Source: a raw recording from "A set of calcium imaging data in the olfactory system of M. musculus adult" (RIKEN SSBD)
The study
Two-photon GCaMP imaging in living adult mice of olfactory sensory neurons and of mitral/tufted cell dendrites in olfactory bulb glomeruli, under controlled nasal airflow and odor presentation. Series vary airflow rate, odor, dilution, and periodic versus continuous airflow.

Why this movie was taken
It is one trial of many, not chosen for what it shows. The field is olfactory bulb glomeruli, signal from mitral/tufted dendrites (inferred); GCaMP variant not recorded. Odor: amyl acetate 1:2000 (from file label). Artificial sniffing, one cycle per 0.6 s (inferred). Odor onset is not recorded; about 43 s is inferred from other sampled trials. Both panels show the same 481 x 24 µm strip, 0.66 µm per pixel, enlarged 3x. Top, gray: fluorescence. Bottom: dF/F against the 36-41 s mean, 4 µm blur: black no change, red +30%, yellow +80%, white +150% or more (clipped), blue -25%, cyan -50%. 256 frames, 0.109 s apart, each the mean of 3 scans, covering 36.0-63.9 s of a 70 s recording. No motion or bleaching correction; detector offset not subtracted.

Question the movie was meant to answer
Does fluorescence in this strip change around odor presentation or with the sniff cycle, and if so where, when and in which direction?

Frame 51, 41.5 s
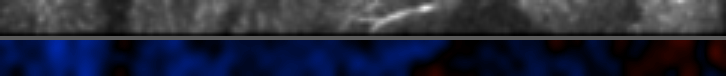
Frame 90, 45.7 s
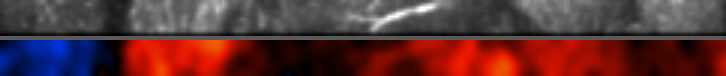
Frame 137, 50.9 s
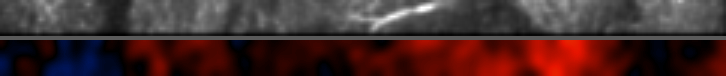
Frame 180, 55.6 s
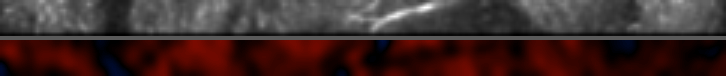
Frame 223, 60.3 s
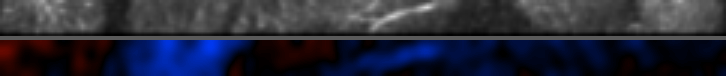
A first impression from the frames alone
Mean calcium and sniff modulation change independently in neighbouring glomeruli. Seen and measured in the notes: the first-gap glomerulus rises 30-37% while its sniff rhythm hardly grows. Neuropil beyond the process rises by a similar amount, but its rhythm grows about fourfold. The first end patch drops about 8% on average and keeps its rhythm. Inference: these look like a tonic response, a phasic gain increase and a subtractive offset to the same odor and airflow, so glomeruli may differ in how they separate odor level from sniff timing. Indicator saturation or slow decay could flatten the rhythm in the first-gap glomerulus, but its rise is not larger than its neighbour's.

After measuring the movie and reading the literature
One odor reshapes airflow rhythm differently between glomeruli
In a single trial, the same odor and airflow raised average calcium in two patches of mouse olfactory bulb, but made the sniff-timed rhythm about three times larger in one patch and about a quarter smaller in the other.

The tests that would decide this, repeats, an odor-free trial, continuous airflow and sensory-axon imaging, could not be run: there is one trial and no companion movie.

The bright patches of this strip of olfactory bulb neuropil already pulse with the artificial sniff at 1.66 Hz before any odor. From about 43.4 s they part ways. The patch beyond the bright process rises 32% over the odor window and its rhythm grows 3.4-fold. The first-gap glomerulus starts about one sniff later, rises 40% early and 22% over the window, and its rhythm falls to 0.76 of baseline. The first end patch dims 7% and its rhythm falls to 0.74. The contrast between the first two is 4.6-fold [3.6-6.0].

So mean and rhythm can part, but in 1 of 7 regions here; elsewhere they move together (3 of 7) or the rhythm does not change significantly (3 of 7). The first reader's labels need correcting. The end patch is not subtractively offset, since its rhythm shrinks with its mean. 'Gain increase' beyond the process cannot be told from added sniff-locked odor excitation. The first-gap rhythm shrinks rather than hardly growing, though early in the odor the loss is small (0.83 [0.72-0.97]).

Two results weaken the independence reading. The rhythm loss in the first-gap glomerulus equals that in its neighbour, so a shared loss of airflow drive plus a tonic rise in one glomerulus would do. Its rhythm also peaks about 40 ms earlier during odor, but low-amplitude epochs without any onset show phase changes as large, so the advance stays unproven.

The first reader's own doubt, saturation, fails. Near its baseline brightness the first-gap rhythm is still reduced, and after odor, when dimmer, it is smaller still. A constant rhythm added to its slow trend is recovered unchanged, and the three-scan averaging scales all patches equally. Sniff-locked image shift is small. Slow axial drift could contribute to the post-odor loss.

What is seen is the pattern of means and amplitudes. The cause is untested: loss of airflow drive and partial cancellation by odor input at another phase both remain.

The kind of result is known. Glutamate imaging in mouse glomeruli shows that, in one field and for one odorant, some are sniff-coupled and others tonic (PMC8059884). Rat recordings show cell-specific odor effects on respiratory oscillations (PMC3432043). The probable source paper could not be opened and may plot this field. Not found in the passages read is one glomerulus whose mean rises while its existing airflow rhythm falls. It is a lead, not a finding.

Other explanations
1. INDICATOR SATURATION IN G1, about 7%. For: bright early window. Against: at F +5% (52.4-55.5 s) amplitude is still 0.0175 against 0.0242; after odor F is 22% lower, where a saturating curve predicts 1.28x but 0.39x is seen.

2. SLOW INDICATOR DECAY, about 5% as the sole cause. A linear filter scales one frequency equally in all epochs (established principle). State-dependent kinetics remain possible.

3. PHASE CANCELLATION IN G1, about 35%. Odor input about 135 deg from the air rhythm, amplitude about 0.010 (inference from a check vectors). Against: the rhythm stays reduced after odor while the mean falls below baseline. Not separable in one trial.

4. SUBTRACTIVE OFFSET IN THE END PATCH (first reader), about 10%. Against: amplitude falls 26-37% and tracks the mean.

5. PURE GAIN CHANGE IN G2, about 25%. Not separable from added phasic odor input, because the background fluorescence is unknown. A supralinear indicator would exaggerate the growth.

6. MOTION, BLEACHING OR FOCUS, about 7%. Against: sniff-locked shift at most about 0.15 native px inside G1, opposite signs in the same frames, gap and last patch stable. Not excluded: slow axial drift for the post-odor loss in G1 and the process; G1's pattern correlation falls to 0.96.

7. OUT-OF-FOCUS MIXING, about 15% as a contributor. Against: the dark gap carries a rhythm of only 0.001-0.003.

8. PROJECTION, AVERAGING OR EXCERPTING, about 3%. The 3-scan mean scales a 1.66 Hz rhythm by 0.946 in every patch and epoch, so it cannot create differences. The 8-bit gamma display was inverted, with saturated pixels at 0.036%. The excerpt begins at 36 s, so pre-odor variability rests on only 11 cycles. Unsubtracted detector offset alters percentages, not absolute amplitudes or ratios of amplitude.

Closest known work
Nearest opened: PMC8059884 (glutamatergic drive to MT cells; passages read). Same: glomeruli in one field responding to one odorant show either strong or no respiratory coupling, with tonic glutamate rises; suppression occurs; coupling to 2-Hz artificial inhalation falls with concentration; MT calcium largely follows glutamate. Left as new: only a before/during/after comparison of an existing odor-free airflow rhythm in one glomerulus, falling while its mean rises. It was not in the passages read; the whole paper was not read.

PMC7378796 (respiration locking; passages read): sniff-locked GCaMP signal; cites the probable source for airflow locking and a phase advance with airflow frequency. Differs: baseline locking and brain state.

PMC3432043 (rat MT slow oscillations; passages read): odor can create or change the polarity of the respiratory oscillation cell by cell. Differs: single-cell electrophysiology.

PMC6597857 (artificial inhalation, two-photon calcium; passages read): prolonged excitation that may set tonic excitability. Differs: inhalations 4 s apart.

PMC3610170 (passages read): sniff-modulated MT calcium in clean air; odor responses modelled as summed sniff responses.

PMC3027679 (opening only): nasal flow rate reshapes bulbar odor response in rat.

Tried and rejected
Could not be run: repeats, odor-free trial, continuous airflow, other dilutions, sensory-axon imaging.
Came out against the reading: G1 and end-patch rhythm losses are equal (0.98 [0.82-1.16]); sham splits at low amplitude give phase changes of 25 and -32 deg, so the phase advance is not claimed as secure.
Rejected: saturation in G1; colour-scale artefact; sniff-locked motion; frame repeats or clipping; ROI choice; slow-trend leakage (injected rhythm recovered at x1.01); 3-scan averaging; subtractive offset in the end patch.
Internal control: the same fit recovers the obvious G2 growth and shows no significant amplitude change in the process (x0.94, p=0.15) or mid-strip (x1.10, p=0.36) during odor.

